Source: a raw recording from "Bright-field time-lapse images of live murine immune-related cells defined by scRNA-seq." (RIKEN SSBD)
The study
Single live mouse cells were filmed in bright field, then isolated by an automated cell picker and profiled by single-cell RNA sequencing, which gave each cell its type. One set covers three cell lines (T cell, leukemia, hematopoietic progenitor), apparently imaged as a mixture (inferred from the file name); the other covers primary blood CD4+ T, CD8+ T and B cells.

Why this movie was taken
It is one of many recordings in a collection linking label-free images to sequencing-defined cell type, and was not chosen for any event. It shows one cell assigned to the T cell line. Greyscale transmitted light, Nikon Ti2-E, 20x objective, one focal plane; there is no reporter, and brightness depends on optical contrast and focus. 30 frames, 1 min apart, 0 to 29 min. The field is a 32 x 32 µm crop, enlarged 4x to 0.08 µm per pixel, so fine detail is interpolated; contrast is fixed and no frames were dropped or averaged. The crop appears to be re-centred on the cell in each frame (inferred), so travel cannot be read. No treatment is recorded; medium, temperature and substrate are unknown.

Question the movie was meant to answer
What do the shape, outline and internal texture of this live cell look like over 29 min, and do they change?

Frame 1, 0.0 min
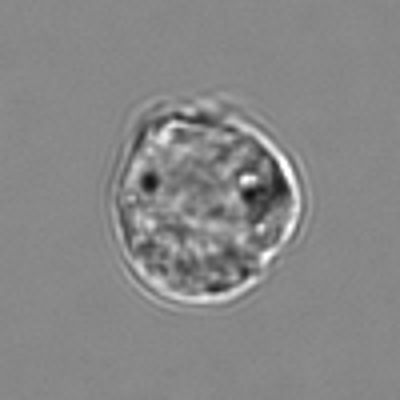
This is a single mouse cell that RNA sequencing assigned to a T cell line. Such cells grow in suspension, and their shape reflects a contest between the contractile actomyosin cortex under the membrane, which rounds the cell up, and local actin assembly or pressure, which pushes the edge outward. With no reporter, contrast comes from refractive index and focus, so organelles can only be inferred. The recording asks how much outline and internal texture change in 29 min, about the range in which cortical remodelling and organelle transport act, though much shorter than a typical cell cycle.

The cell looks intact and probably in interphase. It is about 14-16 µm across, larger than a resting blood lymphocyte and in keeping with a growing line. Its cortex is not uniformly tensed: one flank bulges out, ending at a notch, and the upper margin is irregular, perhaps a ruffle or bleb, while the opposite lower edge is smoothly rounded. A smoother central-upper area is probably the nucleus, with granular, organelle-rich cytoplasm below it. The compact dark body near one side and the bright-dark pair near the bulge could be lipid droplets, lysosomes or vacuoles. One frame cannot show whether the bulge is growing, retracting or stable.

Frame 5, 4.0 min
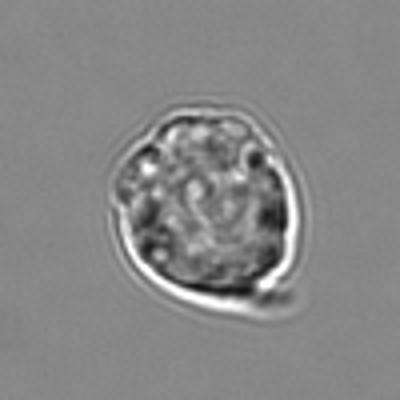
The T cell is actively remodelling its cortex, building and dismantling protrusions within about a minute. The opening bulge is gone by 4 min. In between, a rounded knob 2-3 µm wide formed near the notch and was reduced to a low point a minute later, while a small spike appeared on the opposite upper margin. By 3 min, pointed folds flanked the cell top, and now a thin tongue extends from the lower flank, within about 10° of where the knob stood. The knob is probably a bleb, where pressure lifts membrane off the actomyosin cortex until contraction pulls it back; the pointed folds and tongue look more like actin-driven ruffles. No single protrusion persists long enough to show a stable front, but the return to one flank could mean that its cortex yields more easily.

Overall size holds, arguing against shrinkage or swelling. Granules change position too much to follow one by one, so the dark body noted earlier is not a reliable landmark, nor is the proposed nuclear position. Tumbling of the whole cell or focus change could contribute, alongside organelle transport, but rotation alone would not create the knob or tongue.

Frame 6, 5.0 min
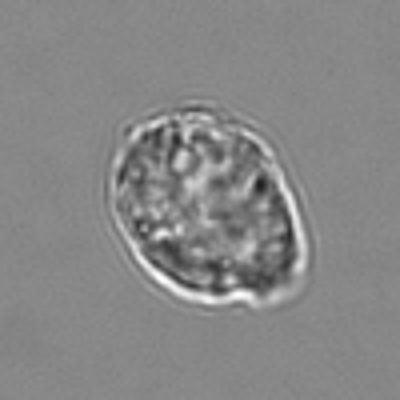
The T cell has replaced its thin tongue with a broad, blunt lobe, and its body now stretches toward that side. At 4 min the tongue looked thin and nearly free of granules. By 5 min the same corner is wider, granular cytoplasm reaches close to its edge, and a shallow notch marks its base on the lower margin. Probably cortical contraction elsewhere pushed cytoplasm into a locally weak or actin-expanding region. The tongue could instead have folded back while a separate bulge formed, and one-minute sampling cannot separate these.

On the opposite side, the indented shoulder has smoothed into a rounder contour, consistent with cortex tension redistributing over the cell. The elongation suggests transient polarity, but one interval does not establish a migrating front.

Most granules rearrange again. A dark body near the flank above the lobe lies about 2 µm from a similar one a minute earlier, but the cytoplasm holds so many such spots that a match this close is expected by chance, so it does not show that an organelle was followed.

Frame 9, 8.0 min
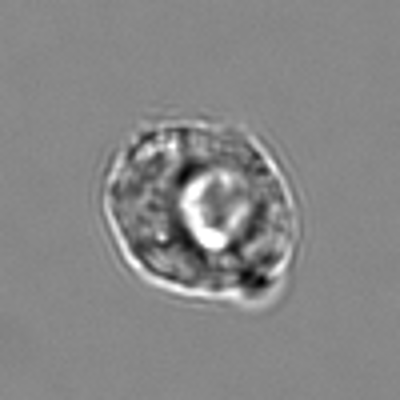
The T cell has retracted its broad lobe and, within one minute, produced a large rounded structure that overlies or sits inside its body. By 6 min the lobe is gone and the cell is rounder, with a pointed fold at its upper corner. At 7 min a thin fin reaches about 3-4 µm from the flank, and a second, very faint flap lies along the lower flank, probably a thin ruffle out of focus. By 8 min the fin is gone and a small blunt bulge stands close to where the faint flap lay. This is also roughly where the 5 min lobe was, so although that elongation did not last, the same flank has protruded again.

The new structure, roughly 6 µm across, is absent at 7 min. It is probably a bleb or curled ruffle on the upper or lower surface, seen end-on, where curved membrane would act as a lens. A macropinosome or vacuole is possible, but one plane cannot place it inside the cell, and debris could also lie over it. Its sudden onset and strong contrast make a newly revealed nucleus less likely.

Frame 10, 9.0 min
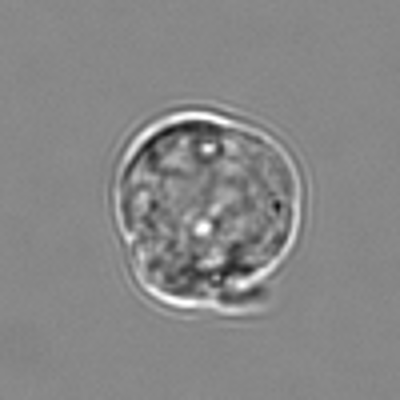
The T cell has lost the large rounded structure within one minute, leaving only small granules where it lay. That makes a lasting vacuole or the nucleus less likely, and favours a transient surface bleb or curled ruffle. A macropinosome usually shrinks more gradually, though focus change or tumbling could hide one, and debris could have drifted off.

The cell's blunt lower bulge has also given way to a thin flap, roughly 4-5 µm long, which lies along the flank with a narrow cleft between it and the body. It looks like a sheet-like ruffle, probably built by actin, but the fold seen face-on at 8 min could instead have rolled to the edge.

The rest of the cortex is now smoothly rounded, apart from a new notch on the opposite lower flank. The granule-rich region between notch and flap may be a separate lobe marked off by local contraction. The body remains about 15 µm across, so these changes did not visibly swell or shrink it.

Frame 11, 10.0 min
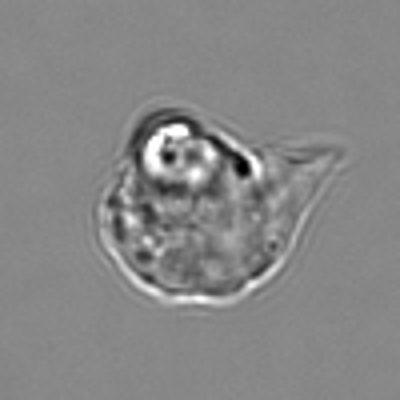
The T cell has deformed in two places at once within a minute: a thin, pointed sheet now extends about 5 µm from one upper flank, and a rounded knob about 6-7 µm across rises at the upper margin. The sheet has few granules and tapers from a broad base, as expected of an actin-built lamella or ruffle. The previous flap and notch are gone, and the lower cortex is smooth.

The knob resembles the 8 min structure in size and strong contrast, but now pushes the outline outward. This strengthens the case that both were surface protrusions, and recurrence makes drifting debris less likely. Its reversed edge contrast suggests that it lies above or below the focal plane. It could be a bleb filled with cytoplasm, or a curled ruffle continuous with the dark fold beside it.

The sheet points about 90° away from the old flap, so it is more likely a new extension than the flap carried round. Internal granules do not match from one minute to the next, however, so a large turn or out-of-plane tumbling cannot be ruled out.

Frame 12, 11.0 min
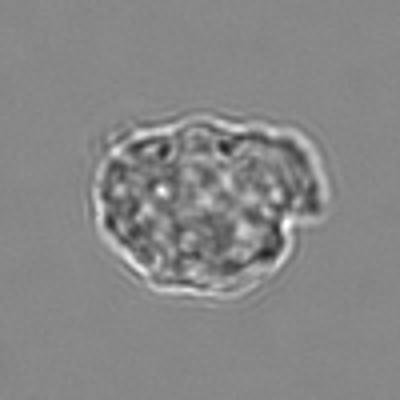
The T cell has withdrawn or folded away both the knob and the pointed sheet within a minute, and it now carries a blunt, hooked lobe on the flank where the sheet was. The lobe overhangs a sharp step by about 3 µm, and granular texture reaches into it. This repeats the 4 to 5 min sequence of a thin extension followed by a broad, cytoplasm-filled lobe. Probably actin extends a sheet first and cortical contraction then pushes cytoplasm in behind it, though the sheet could instead have curled back over the cell.

The knob's disappearance within a minute fits a bleb, which in other cells is usually retracted in about a minute or two as actomyosin reassembles under the membrane, but an unfolding ruffle would look similar. Only a low rise remains at the upper margin, between two dark spots that may be membrane creases or organelles.

The body has widened to about 18-19 µm including the lobe, and is slightly shorter the other way, so it has changed shape without clear swelling.

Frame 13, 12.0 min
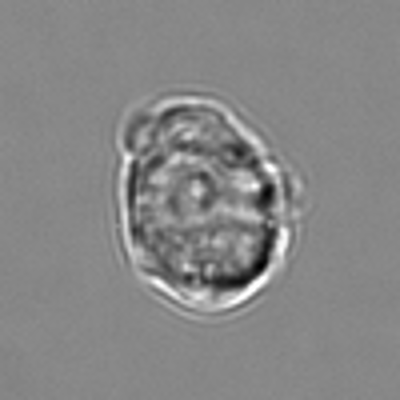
The T cell has lost its hooked lobe and swapped its long axis within a minute: it is now about 17 µm long across the previous direction and only 13-14 µm wide. The sharp step has no counterpart on that flank, so the lobe was probably drawn in by cortical contraction or folded over the body. Simple in-plane rotation should have kept the hook, but tumbling out of plane could contribute. Either way, the widening at 11 min was not lasting polarity.

A granular dome now caps the upper end, bounded below by a dark band, with a 2-3 µm knob at its shoulder, probably a bleb or small ruffle. Faint material beside the opposite flank may be an out-of-focus membrane fold. The dark crescent under the lower cortex suggests steeper or folded membrane, though focus could also deepen it.

A ring 3-4 µm across has appeared centrally. It might be a nucleolus, a vesicle or a surface fold seen face-on; persistence would help to separate these.

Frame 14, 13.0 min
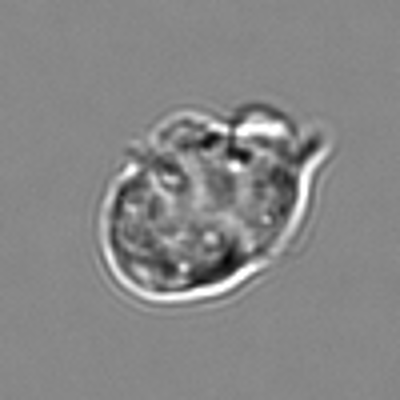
The T cell has crowded its protrusions onto one side within a minute: two rounded knobs, each about 5-6 µm wide and separated by a narrow cleft, now occupy the upper margin, and a thin fin about 3 µm long projects from the flank beside them. The opposite cortex is smooth and continuous, so tension there is probably higher or more even. The granular dome may have been split by a local fold or contraction, or replaced by new bulges.

The knob nearer the fin has the reversed edge contrast seen at 10 min, when a knob and a sheet also coexisted above a smooth lower cortex. That pairing suggests bleb-like bulging and actin-driven ruffling share a weaker cortical region, though tumbling prevents assigning it to a fixed pole. The fin might develop from the faint fold seen at 12 min.

The long axis has tilted again, and the central ring is gone from its position. This weakens the nucleolus reading, although small rings elsewhere could be displaced vesicles.

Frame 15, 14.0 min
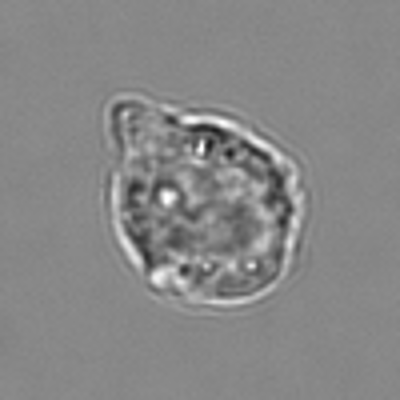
The T cell has taken in both knobs and the fin within a minute, and has pushed out one blunt, hooked lobe about 3-4 µm long at the other end of the formerly knobbed margin. Most of that margin is now smooth, so any weak cortical region was short-lived or has been carried round by tumbling. The lobe contains fine granular texture, which suggests that cytoplasm has entered it; bleb-like pressure or actin-driven spreading could have produced it. A small blister about 2-3 µm across now interrupts the lower cortex, which was continuous at 13 min, and may be a new bleb or a membrane fold.

The body has rounded to about 15 µm without clear swelling. Granules and dark patches now surround a smoother central area, probably the nucleus displacing organelles to the periphery, though a focus change could also reveal it. The bright, dark-ringed body beside this area could be a vesicle or lipid droplet, perhaps the similar body seen nearby a minute earlier.

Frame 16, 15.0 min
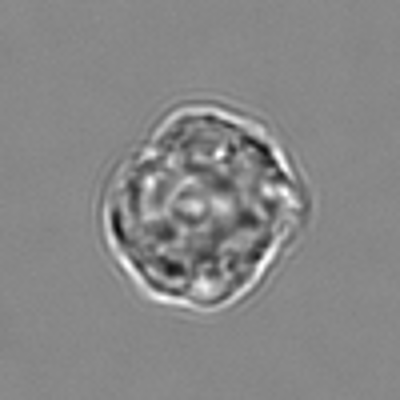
The T cell has drawn in its hooked lobe within a minute and is now close to round, about 16 µm across, with only low relief on its outline. Cortical contraction probably returned the lobe's cytoplasm to the body, leaving the shallow step near its former base, although the lobe could have folded over the surface instead. The lower blister has also gone from its position. A small peak, about 1-2 µm high, now marks the opposite flank, and nearly straight stretches of margin meet at blunt corners, so the cortex is not evenly tensed.

The smooth central area has given way to coarse patches and a curved ridge around a ring about 3 µm wide. This weakens its reading as a clearly visible nucleus; surface folds or a focus change may now obscure it. The ring resembles the one at 12 min, but could equally be the earlier bright body displaced and defocused. A bright-dark pair beneath the upper cortex lies about 1.5 µm from a similar one a minute earlier, too weak a match among so many granules to call it one persistent organelle.

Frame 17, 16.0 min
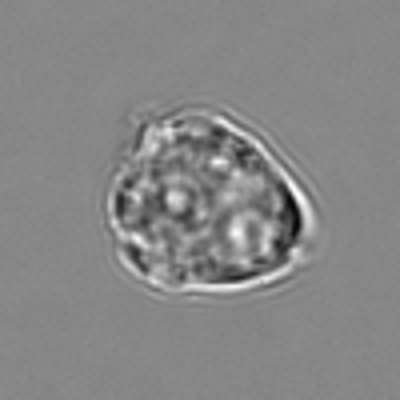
The T cell has changed from nearly round to a blunt wedge within a minute, about 16-17 µm long and 15 µm wide, so it has deformed without clear swelling. Its cortex is now nearly straight along one upper flank and smooth around the broad corner, where the dark crescent suggests a steeper edge. The opposite side is notched and carries a small, thin fin about 2 µm long, probably a ruffle. Uneven cortical contraction could have pushed cytoplasm toward the corner, but this may be another brief elongation rather than lasting polarity.

A bright, dark-ringed body and the bright spot under the upper cortex each lie about 1-1.5 µm from similar features a minute earlier. They could be the same organelles, and a persisting ring would favour a vesicle, droplet or nucleolus, but the interior as a whole does not match its earlier pattern. Tumbling therefore remains a possible contributor to the wedge. The curved ridge around the ring has gone and was probably a fold. A new bright-dark pattern near the corner may be another fold or vesicle.

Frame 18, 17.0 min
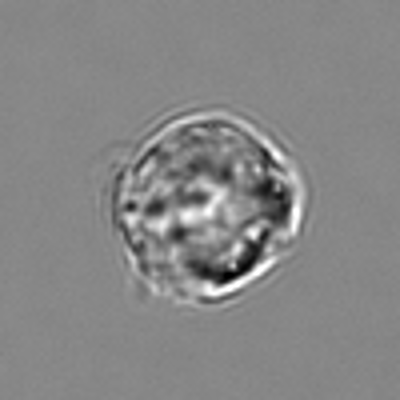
The T cell has pulled its blunt wedge back to a near-round shape within a minute, about 15 µm in both directions, so the elongation at 16 min was again brief. The broad corner has drawn in by under 1 µm, while the notched, finned side has filled out into a smooth arc. Cortical tension probably evened out and let cytoplasm move back, although the fin may have folded over the surface. A low step with faint material outside it remains on that flank, perhaps a new ruffle out of focus.

The dark zone has become thicker and patchy under the lower cortex beside the former corner, with a row of bright spots along its inner side. This could be a membrane fold or a crowded band of vesicles, and focus may deepen it.

The bright, dark-ringed body has no clear counterpart among the new central streaks and dark spots, which weakens the 16 min case for a persistent organelle. Neither the internal texture nor the outline matches that of a minute earlier under a simple turn, so organelle movement, tilting and refocusing all remain possible sources of the new pattern.

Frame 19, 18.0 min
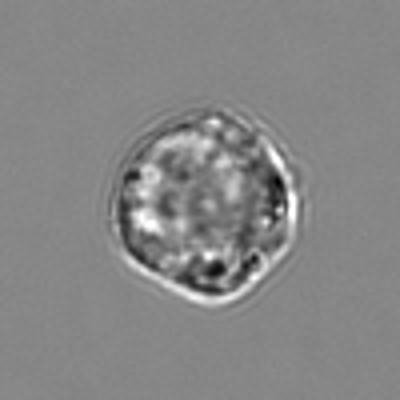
The T cell has stayed compact and evened out its cortex further, holding a near-round shape about 14.5-15.5 µm across for a second frame with no large lobe. The step and faint material on one flank are gone and the lower margin is now continuous, so the presumed ruffle was probably drawn in or folded away. Nearly straight stretches still meet at blunt corners, and a low peak has formed at the upper margin, so tension remains uneven. This looks like a brief lull in protrusion, not evidence that remodelling has stopped.

Inside, the coarse central streaks have given way to a smoother area, with granules and dark bodies mostly around it. This revives the 14 min suggestion of a nucleus displacing organelles outward, although tilting or refocusing could also reveal it. The thick dark band under the lower cortex has broken into separate patches, as expected if a fold partly opened or clustered vesicles spread. A small ring, about 1.5-2 µm across, near the formerly stepped flank is probably a vesicle or droplet.

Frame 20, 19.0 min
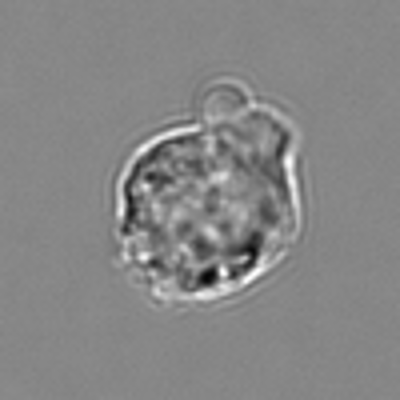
The T cell has ended its lull by pushing out a smooth, dome-shaped bleb, about 4 µm wide and 3 µm high, where the low peak stood on its upper margin. This is the clearest bleb so far: it is round, narrow at the base and almost free of granules, as expected when pressure lifts membrane off the cortex and fluid enters before organelles. In other cells, new blebs start with little cortical actin. Beside it, a broader shoulder containing some texture bulges above a shallow concavity in the flank, probably a cytoplasm-filled lobe next to contracting cortex.

The lower flank on the opposite side, smooth and nearly straight at 18 min, is now ragged with blisters about 1 µm across, perhaps small blebs or ruffles. The cortex has therefore loosened or remodelled at both ends.

A dark body above the lower cortex lies about 1 µm from one seen a minute earlier, but such matches are common among this cell's many dark spots and do not fix its orientation. Turning alone would still not create the dome, which has no counterpart on the 18 min outline. The main body remains about 14-15 µm across, without clear swelling.

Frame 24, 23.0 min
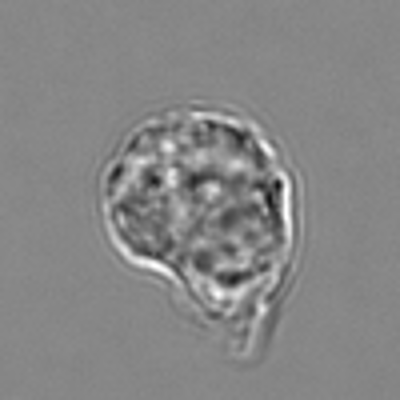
The T cell has passed through two rounds of protrusion separated by near-rounding, and now tapers into a narrow tail. Its dome was gone by 20 min; that quick loss supports the bleb reading. The one sharp corner then visible lay on the lower flank, near the former blisters and far from the dome. By 21 min a lobed projection about 5 µm long extended from the lower pole, with a spike and ruffled margin opposite. Neither had a counterpart on the 20 min outline, so in-plane turning does not explain them.

By 22 min the cell had drawn most of this in, keeping a peaked top and a small flap at the lower margin, about 50° round from the earlier projection. The tail now rises near that flap: one flank is concave, probably from local contraction, and a thin sheet about 4 µm long, probably actin-built, projects from the tip. Protrusion on this lower side in three consecutive frames, the last two close to one site, hints at brief polarity. The tail resembles a uropod, the rear of a migrating T cell, but travel cannot be read.

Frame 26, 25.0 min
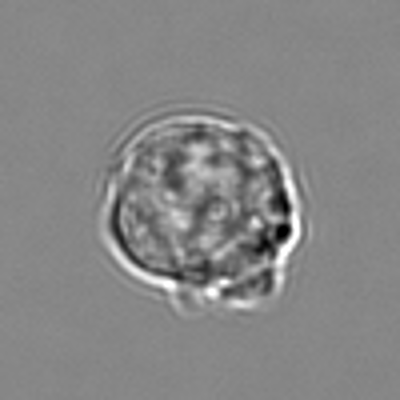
The T cell has withdrawn its tail but kept deforming the same side. By 24 min the tail and its thin sheet are gone and the concave flank has filled out, probably because cortical contraction returned cytoplasm to the body, leaving a notched, granular lobe about 4 µm across near the former tail. At 25 min a similar lobe remains there, now crossed at its base by a bright line that is probably a membrane fold. A faint bulge about 2.5 µm wide, perhaps a new bleb, has formed beside it, while the rest of the cortex has gone from angular to smoothly rounded.

Protrusion within about 20° of one site in four consecutive frames, from 22 to 25 min, strengthens the case for brief polarity, although the tail itself did not last as a stable uropod. This is also the flank that protruded repeatedly in the first nine minutes. Dark material lies along the flank above the lobe and is now more compact near the notch. It could be clustered organelles or folded membrane, with focus adding contrast. The same flank has tended to look darker throughout, so this does not show that the cell kept one orientation. The body, about 15 µm across, shows no clear swelling.

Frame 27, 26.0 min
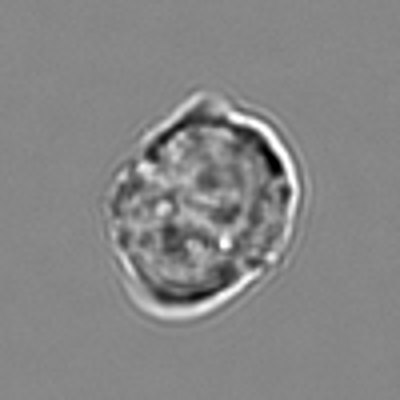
The T cell has ended its run of protrusion at the lower pole and now pushes out on the opposite side. The lobe and faint bulge are gone within a minute, replaced by a smooth, blunt corner, probably because contraction drew their cytoplasm back in. A cap about 2 µm high and 4 µm wide has risen from the rounded upper margin. It is nearly free of granules and a dark band separates it from the cytoplasm, so it may be an early bleb, although its pointed shape also fits a ruffle. The polarity suggested from 22 to 25 min was therefore brief, unless the cell tipped over.

Two dark bodies along one flank may be the earlier pair, shifted about 3 µm along the cortex toward the cap. That would allow some rotation, but bright spots inside do not follow and dark spots are too common for the pair to be identified. The opposite flank is now notched and granular. Length including the cap is about 18 µm, while width holds near 15 µm, without clear swelling.

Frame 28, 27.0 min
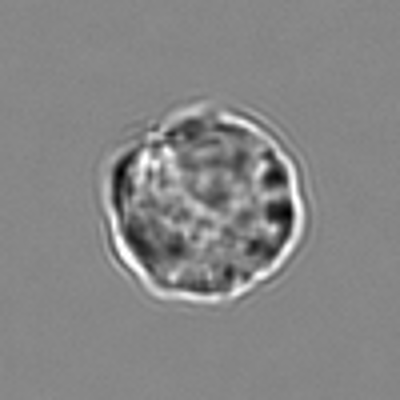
The T cell has pulled in both its cap and its blunt lower corner within a minute and is near-round again, about 15.5 µm in each direction, down from 18 µm long. Contraction of the cortex probably flattened the cap to a low arc beside a small step and pushed cytoplasm sideways, filling out the notched flank, which is now smooth. The quick loss fits either a short-lived bleb or a folded ruffle, so the protrusive switch at 26 min did not set up a new pole. Blunt corners remain, so tension is still uneven.

Two dark bodies along one flank now lie about 3 µm apart, against about 2 µm for the pair seen there a minute earlier, and sit about 1-1.5 µm farther from the former cap. They could be the same pair on a rocking cell or in a flowing cortex, or different spots altogether. More dark bodies and a cluster of bright granules near the step now surround a smoother upper-central area, possibly the nucleus, though tilt or refocusing could also reveal this pattern.

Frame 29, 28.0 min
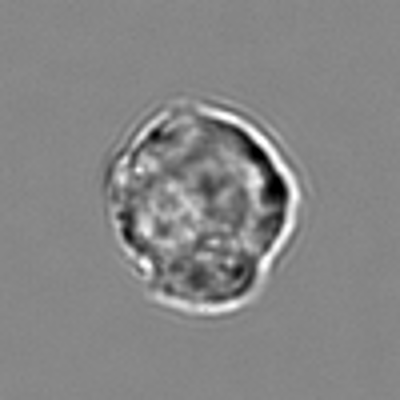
The T cell has ended its second near-rounding by pushing out a broad lobe at the lower pole, about 9 µm wide and 3-4 µm high, set off by a notch on one flank and a step on the other. Dark bodies and granules already fill it, so this is probably cytoplasm squeezed past a locally contracting band of cortex, unlike the clear dome at 19 min. A curved fold at its base may mark that constriction. The flank above the step has become thin and ragged, perhaps with small ruffles.

The gap in the upper edge, the step beside the former cap and the flank's dark bodies all shifted 2-3 µm around the cell in the same sense. The cell or its cortex may therefore have turned by about 20-30°, but the internal texture matches no better under such a turn than between unrelated minutes, and turning alone would not create the lobe. The dark pair now merges into a band under the cortex, from clustering, folding or focus. Length has risen to about 16.5 µm at little changed width, without clear swelling.

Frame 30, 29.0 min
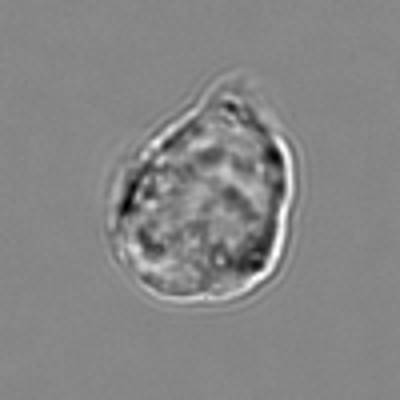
The T cell has drawn in its broad lower lobe within a minute and now tapers at the opposite pole. The notch and step that framed the lobe are gone, leaving a smooth lower margin, so cortical contraction there probably pushed cytoplasm upward. Granules reach close to the tip, but its last 2 µm or so is a thin, faint-edged sheet, probably an actin-built ruffle. Another faint flap, about 5 µm long, lies along one flank outside a dark band, perhaps folded membrane. No internal spot can be matched securely to the previous minute, so the cell could also have turned partly over and carried the lobe out of view. Length is about 18 µm and width 14 µm, a change of shape without clear swelling.

The recording thus ends mid-deformation: over 29 min the cell repeatedly protruded and rounded up, while its overall size held and no single protrusion or pole clearly lasted more than a few minutes. One lower flank did protrude again and again, from 1 to 9 min and from 22 to 25 min. Internal texture changed so fast that frames a minute apart were no more alike than distant ones, but one focal plane cannot separate organelle movement from tilt.

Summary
This cell, assigned to a T cell line, repeatedly deformed and rounded up without settling into a stable polarity. Its shape probably reflects a contest between the contractile actomyosin cortex, which rounds the cell, and internal pressure or actin assembly, which pushes the membrane out. A thin tongue gave way to a granular lobe from 4 to 5 min, and a sheet gave way to a hooked lobe from 10 to 11 min, when a strongly contrasted knob also vanished. From 1 to 9 min, protrusions returned repeatedly to one lower flank. Two knobs and a fin shared the upper side at 13 min. The cell was near-round at 15 min and again at 17-18 min, then raised a clear dome, probably a bleb, at 19 min that was gone by 20 min. A lower projection at 21 min was followed by protrusions near one site on that lower flank from 22 to 25 min, including a tail at 23 min. The cell rounded again at 27 min, extended a lower lobe at 28 min and tapered at the opposite pole at 29 min. The main body stayed roughly 14-16 µm across, without clear swelling or shrinkage.

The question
The movie answers clearly for shape and outline, and partly for texture. Outline changes nearly every minute: bulged with a notch at 0 min, sheet and knob at 10 min, near-round at 15 min, tailed at 23 min and tapered at 29 min. Smooth arcs, blunt corners, clefts and ragged margins alternate, while overall size holds. Internal texture is granular, with dark bodies, bright spots, occasional rings and a sometimes smoother area that may be the nucleus (0, 14, 18 and 27 min). Frames a minute apart are no more alike inside than frames many minutes apart, so no organelle can be followed and turning of the whole cell cannot be excluded. Tilt, focus and overlying folds cannot be separated from organelle movement. Two other recordings of the same T cell line kept much steadier outlines, and one clearly retained its texture from minute to minute, while a leukemia-line cell deformed even more. This activity is therefore not a dependable mark of the T cell line.

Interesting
1. Thin, granule-poor extensions were twice followed by granular lobes on the same side (4-5 and 10-11 min), and a faint flap at 7 min preceded a blunt bulge nearby at 8 min. Actin may open a path that contraction then fills with cytoplasm. Confidence is low, since folding could look similar and the order reversed at 8-9 min. Filming F-actin and myosin II every few seconds, with Arp2/3 or myosin inhibition, would test this.

2. Protrusion favoured the same lower flank in two periods: in six of the nine frames from 1 to 9 min, and in all four from 22 to 25 min, with a uropod-like tail at 23 min. This is more clustered than randomly placed protrusions would be, and could reflect a locally weaker cortex or failed attempts at polarity. Confidence in the clustering is moderate and in its cause low, because travel is unreadable and the cell may tip. Uncropped tracking with uropod markers (phosphorylated ERM proteins, CD44), with and without ICAM-1 or chemokine, would test it.

3. Strongly contrasted round structures appeared at 8 and 10 min, and each was gone a minute later. They are probably blebs or curled ruffles above or below focus, though macropinosomes remain possible. Blebs in other cells expand in about 10-30 s and retract over 1-2 min [PMC4632591], so one-minute sampling would catch only a frame or two of each. Confidence in their being surface structures is moderate. Fast z-stacks with a membrane dye and fluorescent dextran would separate these.

